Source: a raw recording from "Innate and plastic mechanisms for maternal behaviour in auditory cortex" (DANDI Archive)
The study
Virgin female mice can learn to retrieve isolated pups while co-housed with a mother and litter. The authors imaged calcium in excitatory or inhibitory neurons of auditory cortex while playing pure tones, recorded pup calls, or calls morphed in tempo, at several stages of co-housing, to ask how far sensitivity to pup calls is innate and how experience and oxytocin shape it.

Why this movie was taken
It belongs to the series from one initially pup-naive virgin (C57BL/6), imaged here after 5 days of co-housing while pure tones in half-octave steps were played. Sound times are not stored, so no change can be tied to a tone. One grey panel shows two-photon imaging in vivo of a calcium indicator (type not recorded) in inhibitory neurons; a cell brightens as calcium rises with firing. The clip is 58.62 s (230 frames, about 0.26 s apart) from raw frames 987-1220 of 1450. Each frame is a running mean of 5 frames (1.3 s), lightly smoothed, so brief events are blurred; fine flicker is photon noise. Contrast is fixed; motion and bleaching are uncorrected. Scale is not recorded, and the picture may be rotated or mirrored.

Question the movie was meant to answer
Do inhibitory neurons in auditory cortex change in brightness while tones are played, and which cells, when and by how much?

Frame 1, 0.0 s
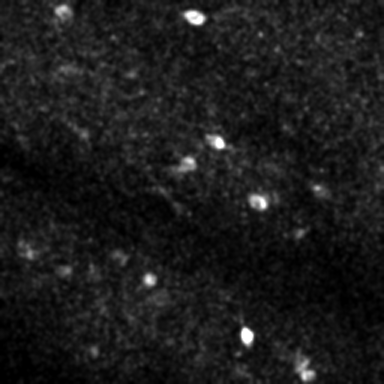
Inhibitory interneurons of auditory cortex are scattered through this plane, about a dozen or more cell bodies set in a faint mesh of processes. The sparseness fits a class that makes up only a minority, roughly a tenth to a fifth, of cortical neurons in other work. These GABA-releasing cells are driven by thalamic and local excitatory input, and they in turn limit how strongly, how long and to which frequencies their neighbours fire. When one spikes, calcium enters through voltage-gated channels, binds the indicator and brightens the soma, then is pumped out over roughly a second or more. The tones probe which cells this virgin's cortex recruits after five days beside a mother and pups.

At this moment a few somata are far brighter than the rest, and several have a dimmer centre, as expected of indicator kept out of the nucleus, which suggests healthy cells. Short stubs leaving some somata are probably proximal dendrites. One frame cannot say whether the brightest cells are firing or simply hold more indicator or resting calcium; subtypes such as fast-spiking parvalbumin cells can also fire tonically. The darker band running obliquely between the cell groups is probably the shadow of an overlying blood vessel.

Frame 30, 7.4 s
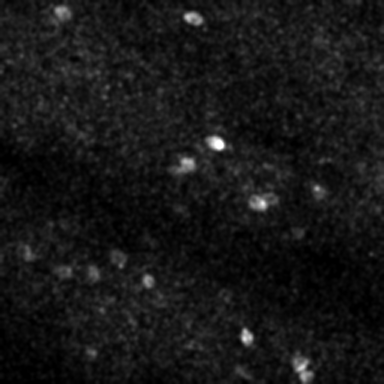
Several interneurons are probably clearing calcium from recent firing as the clip begins, and a group of them brightens together near 6 s. The small round cell below the dark band shows it best: its soma fades almost into the background by 2.6 s, stays low through 4.9 s, then rises about fourfold to a peak at 6.1-6.4 s and is already falling at 7.4 s, always in the same place. The elongated cell nearer the lower edge dims and rebounds at about the same times, by roughly one and a half fold, but never goes dark, so it probably holds more indicator or keeps firing between bursts. A faint neighbour of the small round cell and the cell farthest right also rise near 6 s. The decay over a couple of seconds fits calcium clearance, stretched by the averaging.

Other cells keep different time. The top-edge cell loses almost half its signal by 2.3 s and rebounds at 3.3 s, while the lower central cell is brightest near 3.6 s. This mixed timing argues against a focus shift alone. Shared input, perhaps from a tone or arousal, could link the 6 s responders.

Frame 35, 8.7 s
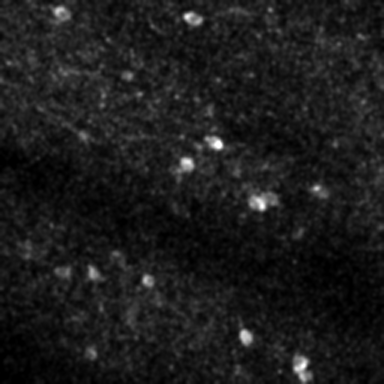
Interneuron processes and several somata brighten together here, which fits a brief shared drive reaching the local network. From about 7.9 s thin neurites emerge across the tissue above the dark band and the neuropil rises by about a sixth over its level at 7.4 s. At the same time a small soma appears above the band, one of the small cells at the left below it brightens by about half, and the lower central cell and the ring-shaped neighbour of the cell to its right gain signal. Dendrites filling with calcium would make fine processes stand out in this way while somata keep their places, as most do.

Not every cell joins: the farthest-left cell below the band keeps fading, and the elongated cell has not regained its 6 s level. The upper left cell looks more like a ring around its dark nucleus, so a small change of depth as the mouse moves could contribute, since it too can bring neurites and new somata into view. The field hardly slides sideways here, so nothing in the frames shows that movement directly, and synaptic drive remains at least as good a reading.

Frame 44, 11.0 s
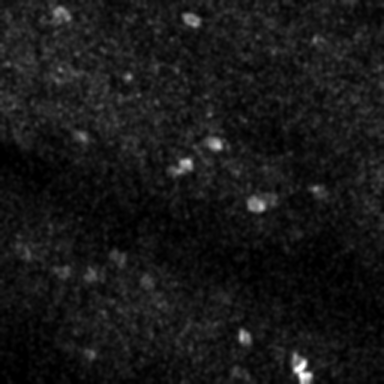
The shared activity near 9 s subsides, and calcium is probably being cleared from many of these interneurons together. The neuropil falls back and the fine neurites above the dark band are mostly lost by about 9.7-10.2 s. The small soma above the band, the small cell toward the lower left and a small cell at the left below the band all peak at about 9.2-9.5 s and lose roughly half their signal by 11.0 s. The small round cell below the band dims steadily over the same time. It also looks broader, but it had a similarly broad, faint outline when it was dim near 5 s, so this need not mean that it is leaving focus.

The pair at the lower edge goes the other way: both cells brighten from about 9.7 s and stay bright, the upper by about a quarter and the lower nearly twofold. Firing of these two alone could do this, although their outlines change a little. The upper central cell fades after 9.7 s as its bright side evens out, so calcium clearance and a different cut through the soma remain hard to separate there.

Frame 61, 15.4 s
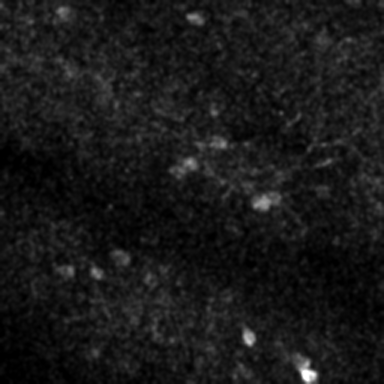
The elongated interneuron near the lower edge probably fires a burst here, the most convincing calcium rise so far. Its soma is moderate until 11.8-12.0 s, peaks near 13.3 s at a little over twice that level and falls back to near its starting level by 15.4 s, while its outline hardly changes. A fast rise and slower fall fit spike-driven calcium entry followed by clearance.

It is not alone. The small round cell below the band doubles, the upper central cell gains about 70%, and a small soma at the dark band's edge appears from almost nothing, all peaking at 13.1-13.3 s; the neuropil rises by about a tenth. The upper cell of the lower-edge pair follows about half a second later. The upper left cell, the lower central cell and the cell to its right change little, so the rise picks out some cells rather than brightening the whole plane. Shared input is the likeliest link, with a passing change of depth as the rival.

From about 13.5 s the field slides sideways by about a third of a soma width, and by 15.4 s fine neurites reappear above the band. The late dimming therefore cannot all be read as calcium clearance.

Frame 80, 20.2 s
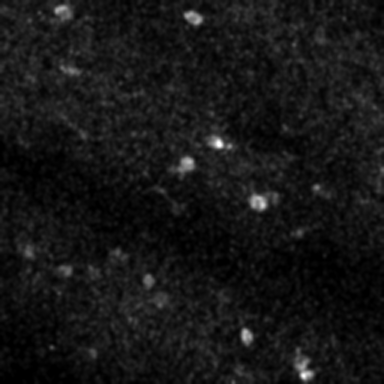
Interneuron processes light up across the tissue here, probably as dendrites fill with calcium during strong shared drive. By 16.1 s thin neurites, some forked, stand out on both sides of the dark band, and at 16.6 s the neuropil is about a quarter brighter than at 14.3 s; by 17.9 s the neurites are mostly lost. Meanwhile the lower central cell, the cell to its right and several small somata below the band stay in place and recognisable, which a large change of depth would not easily allow. The field has just slid sideways, so the mouse may have moved, and movement-related arousal could supply the drive. A smaller change of depth remains a rival, because the upper central soma breaks into a row of small spots.

As the neurites fade, the upper left cell doubles by 17.4 s and the top-edge cell rises more than two and a half fold to 17.9 s, showing as a clear ring around its dark nucleus, then both fall back. Firing fits this sequence well. The upper central cell brightens steadily from 17.9 to 20.2 s while the lower central cell changes little, so calcium entry is likely to contribute. The lower-edge pair stays bright to 18.7 s, then dims, perhaps through clearance.

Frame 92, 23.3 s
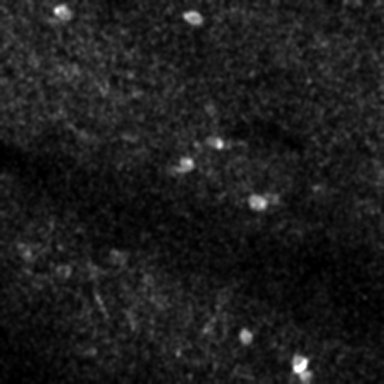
The interneurons are quiet at first, then their processes and one of the lower-edge pair brighten abruptly after about 22.5 s. From 20.2 to 21.2 s the curved neurite at the band's edge disappears and the small round cell below the band dims slightly while most bright somata hold. The neuropil stays low until about 22.5 s, then climbs, and by 23.3 s thin neurites stand out below the band. Some of them run where neurites appeared near 16 s, among somata that have kept their places. The same dendrites filling with calcium again would explain this; a return to the same depth would too.

The upper cell of the lower-edge pair jumps by 23.3 s to well over twice its level at 22 s, and its partner does not share the rise. This is a good candidate for a burst, arriving with the neuropil as if both followed a common input. The upper left cell also strengthens.

The upper central cell dips near 21.2 s, partly recovers, then dims as the neuropil brightens, so it is not part of this response.

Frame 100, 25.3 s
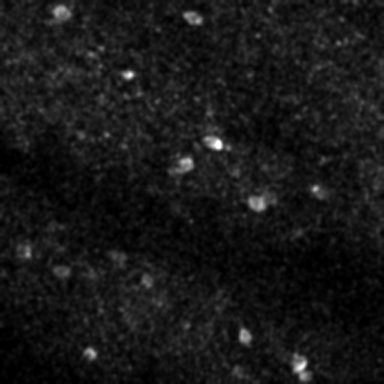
The network response passes from processes to cell bodies. The neuropil peaks near 23.8 s, more than a third above its level at 21.5 s, and the thin neurites below the dark band persist to about 24.3 s and are lost by 25.1 s. As they fade, separate small somata rise at fixed places on both sides of the band: one above it climbs from almost nothing to bright by 25.1 s, one toward the lower left more than doubles, and the small round cell below the band gains more modestly. Cells firing a little after a shared synaptic drive would give this order. A drifting plane could also exchange processes for somata, but the lower central cell and the cell to its right keep much the same outlines.

The upper central cell doubles between 23.8 and 25.1 s, and its whole soma fills out. Calcium entry is likely to contribute, although the spot beside it leaves some room for a changed cut.

The upper cell of the lower-edge pair peaks at 24.1 s and has lost about a third of its signal by 25.1 s. Its rise and fall over a few seconds fit a burst followed by clearance, timed with the neuropil.

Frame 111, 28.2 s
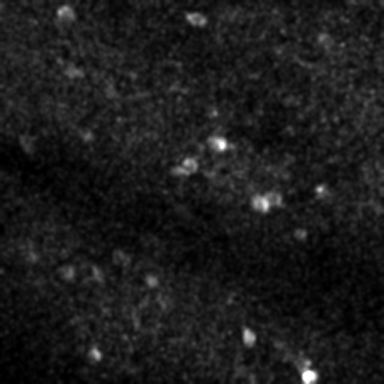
Several interneurons probably clear calcium while one of the lower-edge pair begins a large rise. The small soma above the dark band peaks at about 25.6 s and fades steadily until it is lost by 28.2 s, a decay over about two seconds that fits clearance. The upper cell of the lower-edge pair also continues its fall, to less than half its level at 25.1 s by 27 s.

Its partner goes the other way: from 26.1 s it climbs threefold to become the brightest soma here by 28.2 s. Two neighbours taking turns could reflect different inputs. This cell sits at the very edge of the field, however, and from about 26.6 s the whole field slides sideways by about a third of a soma width, so movement may add to its rise.

Toward 28.2 s a small soma emerges at the edge of the band, and the cell to the right of the central pair gains a ring-shaped neighbour with a dark nucleus. Both could be starting to fire or entering the plane with the slide. The upper central cell stays bright as its neighbouring spot disappears by 26.6 s, so the spot is a poor guide to its brightness; its later dip and partial recovery are too small to call firing.

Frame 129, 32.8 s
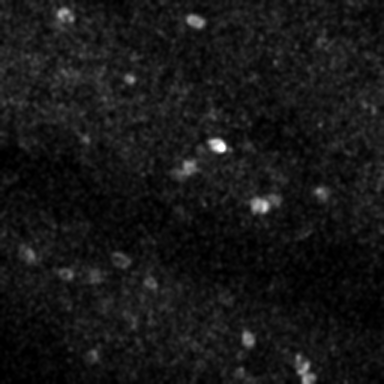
This is the broadest shared response so far: processes brighten first and several interneurons follow. The neuropil rises by about a quarter to a peak at 28.8 s, about 5 s after its peak at 23.8 s, and fine puncta stand out. Within a second the small round cell below the band rises fourfold (29.4 s), the cell farthest right about two and a half fold, and the ring-shaped neighbour of the cell beside the central pair nearly threefold (29.2 s), each in place. The small soma above the band follows by 31-32 s. The fall of most of these over one to two seconds fits calcium clearance, so the small round cell's faint ring at 32.8 s may simply be its resting outline. The field had just slid, so depth may add to some rises, but it would not easily stagger them like this.

The upper central interneuron probably fires too, with its calcium held high for several seconds. Its soma climbs by about 70% from 27.7 s to 31.2 s and eases only slightly by 32.8 s, keeping much the same elongated outline. Repeated spiking would be needed to hold it.

The lower cell of the lower-edge pair loses about 60% of its signal by 30.7 s while its partner stays dim, so the two do not swap; clearance after a burst is enough.

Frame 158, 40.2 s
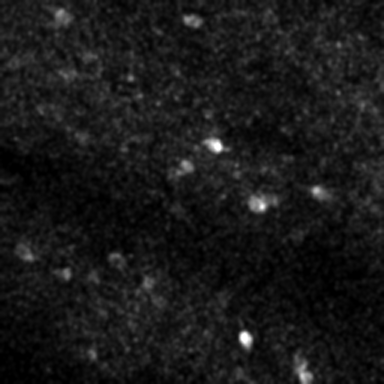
Two small network responses follow each other about 5 s apart, continuing the spacing of the last two. The upper cell of the lower-edge pair more than doubles to a peak at 34.0 s, then rises again by about 70% at 39.2 s, and each time the neuropil brightens by less than a tenth. The lower cell of the pair joins only the second time. Such even spacing suggests an outside pacemaker, and tones played at a fixed interval are an obvious candidate, although sound times are unknown.

The elongated cell near the lower edge probably fires after each of these. Its soma rises by about 70% from 34.0 to 35.8 s, sags, then gains about half again from 38.9 to 40.3 s, with its width almost unchanged. The cell farthest right doubles over the second of these rises. The lag of one to two seconds fits a burst that builds after the initial input.

The upper central cell dips near 34 s and 39 s and recovers each time, so it is briefly suppressed or cut differently when the pair cell is brightest. The cell to the right of the central group dims only near 38.5-39 s, not at 34 s. Inhibition from neighbouring interneurons could cause such dips, but this is a guess.

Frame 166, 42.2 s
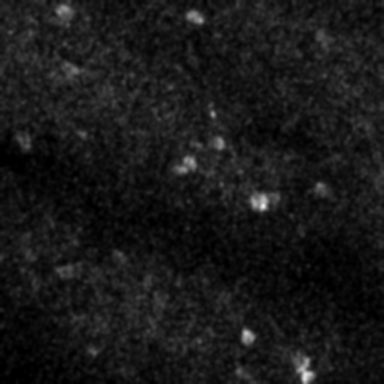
Interneurons that had just brightened now lose signal together, probably as calcium is cleared after their shared firing near 40 s. The elongated cell near the lower edge, the cell farthest right and the upper central cell all dim from about 40.4-40.7 s; the elongated cell loses nearly half its signal by 42.2 s while its soma keeps the same width, and the upper central cell falls faster still. A common decline over about two seconds in separate cells fits clearance, and most of it comes without a new outline in the elongated cell.

The tissue also moves. The field slips by a fraction of a soma width, the cell to the right of the central pair shows a ring around its dark nucleus and then two bright sides, and a spot sharpens above the central pair as faint somata emerge at the band's left edge and several below the band fade. The upper central cell loses its short process as it dims, so a changed cut probably adds to its fall. For the elongated cell, clearance is the simpler reading, which strengthens the case that its rise at 40.2 s was firing.

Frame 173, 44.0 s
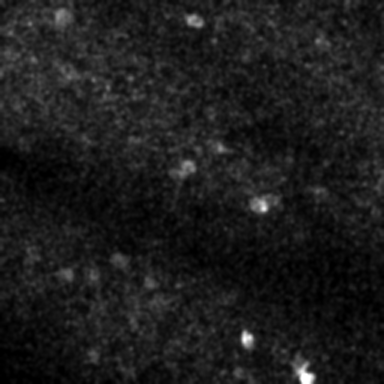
A new network response builds, on the roughly 5 s spacing of those before it. The neuropil brightens toward 44 s, and both cells of the lower-edge pair rise together: the lower gains about 60% from 42.5 s and the upper about half from 43.0 s. The elongated cell climbs by about 70% from 42.5 to 44.0 s without changing its width, and a small soma at the left below the band comes up from near background. Several interneurons receiving common excitation would behave like this, and their processes would brighten with them.

The upper central cell goes its own way, shrinking from a round soma to a small point with a short process, while the spot above it is lost. It may have fallen to a low resting calcium level, so that only its brightest part shows, or the plane may now pass beside its soma. The field slides slightly as one, fastest between about 42.5 and 43.5 s, so a changed cut is possible. The lower central cell keeps its shape as a thin neurite, probably a dendrite, comes into view beneath it, and the cell to its right loses little signal; the plane has therefore not moved far.

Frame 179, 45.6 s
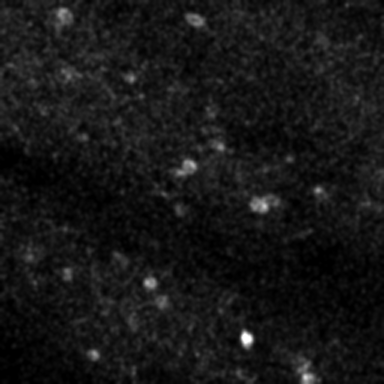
The response passes from processes and the lower-edge pair to another set of interneurons. The neuropil peaks at about 44.3 s and then dims, while the small round cell below the band triples from 44.0 to a peak at 45.1 s and is already easing at 45.6 s. Over the same second its faint neighbour doubles, the small cell toward the lower left more than doubles, and a small soma above the band reappears where it has brightened before. The elongated cell reaches its peak at 45.1 s, about twice its level at 42.5 s. These cells lie apart, rise in place and crest within about half a second of each other, so shared firing after the neuropil signal is the likeliest explanation.

The lower-edge pair falls by about half as they rise, having peaked at 44.0 s. Interneurons with earlier and later responses to one input would give this order, and clearance explains the pair's fall.

Depth may still contribute: the dendrite beneath the lower central cell gives way to a small soma within the dark band, another neurite appears to its left, and the top-edge cell opens into a clear ring around its nucleus.

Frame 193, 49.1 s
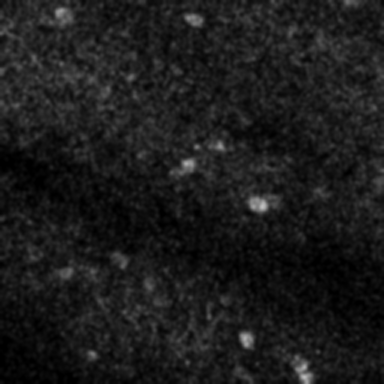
The interneurons that fired near 45 s clear their calcium, the network falls quiet, and a new signal starts in the processes. The elongated cell drops to about half by 46.8 s and then holds a moderate level in the same place. The small round cell below the band, its fainter neighbour and the small cell toward the lower left lose about half their signal or more over the same second or so. This common decay at fixed positions fits clearance after the shared burst, and the elongated cell's dimmer centre is what indicator kept out of the nucleus would show once calcium is low. Small somata within and above the band and a thin neurite are lost too, so some drift may add to it.

From about 47 to 48.5 s the neuropil is at its dimmest. It then brightens on both sides of the band, by about a quarter at 49.1 s, and fine neurites appear near the elongated cell as the small cell toward the lower left starts to rise. The onset comes about 5 s after the last one. Synaptic drive to dendrites is the likeliest reading, since the cell right of the central pair and the other large somata hold their places and brightness.

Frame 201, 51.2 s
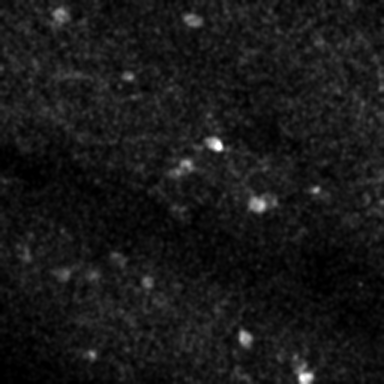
The network response peaks in the processes and then recruits cell bodies, as it did about 5 s earlier. The neuropil crests near 49.7 s, more than a third above its level at 47.6 s, then dims, and the fine neurites near the elongated cell are lost. Below the band, some of them lie along paths that lit up near 16 and 24 s, which suits the same dendrites being driven again, although a return to one depth would do so too.

Somata follow within about a second. The small cell toward the lower left peaks near 50.2 s at about three times its level at 48.5 s, staying compact and in place, and falls by 51.2 s; the small round cell below the band nearly triples to about 50.7 s. Brief bursts fit both. The elongated cell rises only by about a quarter, much less than near 45 s.

The upper central cell changes most, filling from a faint patch into one of the brightest somata by 50.4 s, about four times brighter at 51.2 s. Neighbouring large somata change little, so firing probably drives much of this, but its side spot vanishes as the soma fills out, so a better cut may contribute. The lower cell of the lower-edge pair starts to climb.

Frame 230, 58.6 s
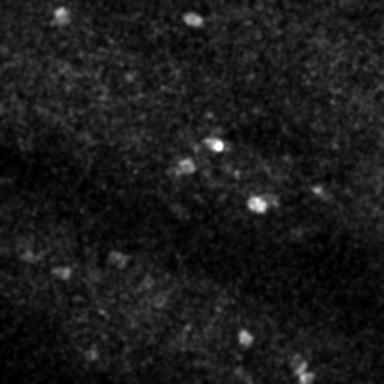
The interneurons stay active in turn to the end of the clip. The lower cell of the lower-edge pair climbs to a peak at 53.0 s, about twice its level at 50 s, and fades by 57 s. At 54.8 s, about 5 s after the last neuropil peak, the neuropil brightens again by about a sixth; the upper cell of the pair rises with it by about 80%, and the small cell toward the lower left more than doubles from 52.7 s and fades after 56 s. These short rises in place fit bursts and clearance better than one shift in depth. The small soma above the dark band fades after 53 s and is nearly lost by 56 s.

The cell right of the central pair shows a clear event of its own. After opening into a ring it climbs from 52.7 s to the end, gaining about 60% to its highest level, and its ring partly fills. Sustained firing could do this, though a changing cut may help fill the ring. The cell farthest right also doubles between 54 and 57 s.

The upper central cell stays very bright for over seven seconds. High indicator content, raised resting calcium or repeated spiking could sustain that; one brief burst would not. Sound times are unknown, so the link of any rise to a tone stays an inference from spacing.

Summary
Inhibitory interneurons restrain the strength, duration and frequency tuning of their neighbours' responses in auditory cortex. When they spike, calcium enters the soma and brightens the indicator, then is cleared over a second or more. In this plane a dozen or more somata lie among fine processes, and a few stay much brighter than the rest.

The activity comes in repeated network responses. The neuropil, the mesh of interneuron processes, brightens by about 7-40% near 3.3, 8.8, 13.3, 23.8, 28.8, 34.3, 44.3, 49.7 and 54.8 s, times that fit one spacing of about 5.1 s with some beats weak or missing. At 23.8 and 49.7 s thin neurites stand out, and some run along the same paths. Somata often follow by about half a second to one and a half seconds: the small round cell below the band near 29.4, 45.1 and 50.7 s, and the elongated lower cell at 35.8, 40.3 and 45.1 s. Other rises fall off this rhythm, including a shared one near 6 s and the most widespread lighting of neurites at 16.6 s, after the field had slid sideways. The upper central cell is bright at 0 s, faint at 15.4 s, bright at 29-33 s, a small point at 44.0 s and bright again from 51 s.

Movement is real but modest: the field slides by up to about a third of a soma width at 13.5-15.5, 26.6-28.2 and 41-44 s. Depth may change too, and probably adds to some rises.

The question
Yes, interneurons change brightness while tones are played. Above local background, somata rise by about one and a half to five times and fall over one to three seconds; these are approximate, because the indicator, baseline and depth are not controlled and the brightest somata are clipped. The elongated cell is the best single case: it more than doubles by 13.3 s and repeats this at 45.1 s with its width unchanged. The small round cell rises about fourfold near 6.4, 29.4 and 45.1 s in the same place.

Sound times are not stored, so no rise can be assigned to a given tone. The spacing is still informative. Nine of the eleven neuropil rises fall on a 20-frame rhythm, and another tone recording from the same mouse and stage shows the same rhythm, at the same point in its frame count, much more strongly: there the neuropil nearly doubles while the vessel and somata stay put. Tones delivered at a fixed interval are the likeliest cause. Among somata, the upper cell of the lower-edge pair (peaks at 24.1, 34.0, 39.2, 44.0, 49.2 and 54.8 s) follows it best, and the small round cell follows it after a delay; the evidence for single cells is suggestive only. A twitch evoked by each sound could change depth on the same rhythm, but the sideways slides do not follow it.

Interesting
1. Processes seem to lead cell bodies. The neuropil peaks first at 23.8, 28.8, 44.3 and 49.7 s, and several somata crest later. Shared synaptic drive followed by selective firing would do this. Confidence is moderate for the order and low for the cause. Sound times, faster imaging and a calcium-independent second label would test it.

2. Several somata touch or lie very close together: the lower-edge pair, the right cell with its ring-shaped neighbour, and the lower central cell with its side patch. Cortical interneurons are often electrically coupled, in one study equally within and between regular- and fast-spiking types (PMC5511827). The lower-edge pair, however, often peaks at different times (24 and 28.7 s), which gives no support for strong coupling. Depth stacks and paired recordings would test it.

3. The upper central cell and the cell to its right are about as bright at the end as at the start, but the small round cell is nearly lost and the elongated and top-edge cells have about half their opening signal. Uniform bleaching would not spare two cells, so the others' opening brightness may include recent firing. The 16.6 s event may reflect movement: locomotion raises activity in several interneuron classes of visual cortex (PMC5030095). Confidence is low. Recording locomotion and pupil size with volumetric imaging would separate these.

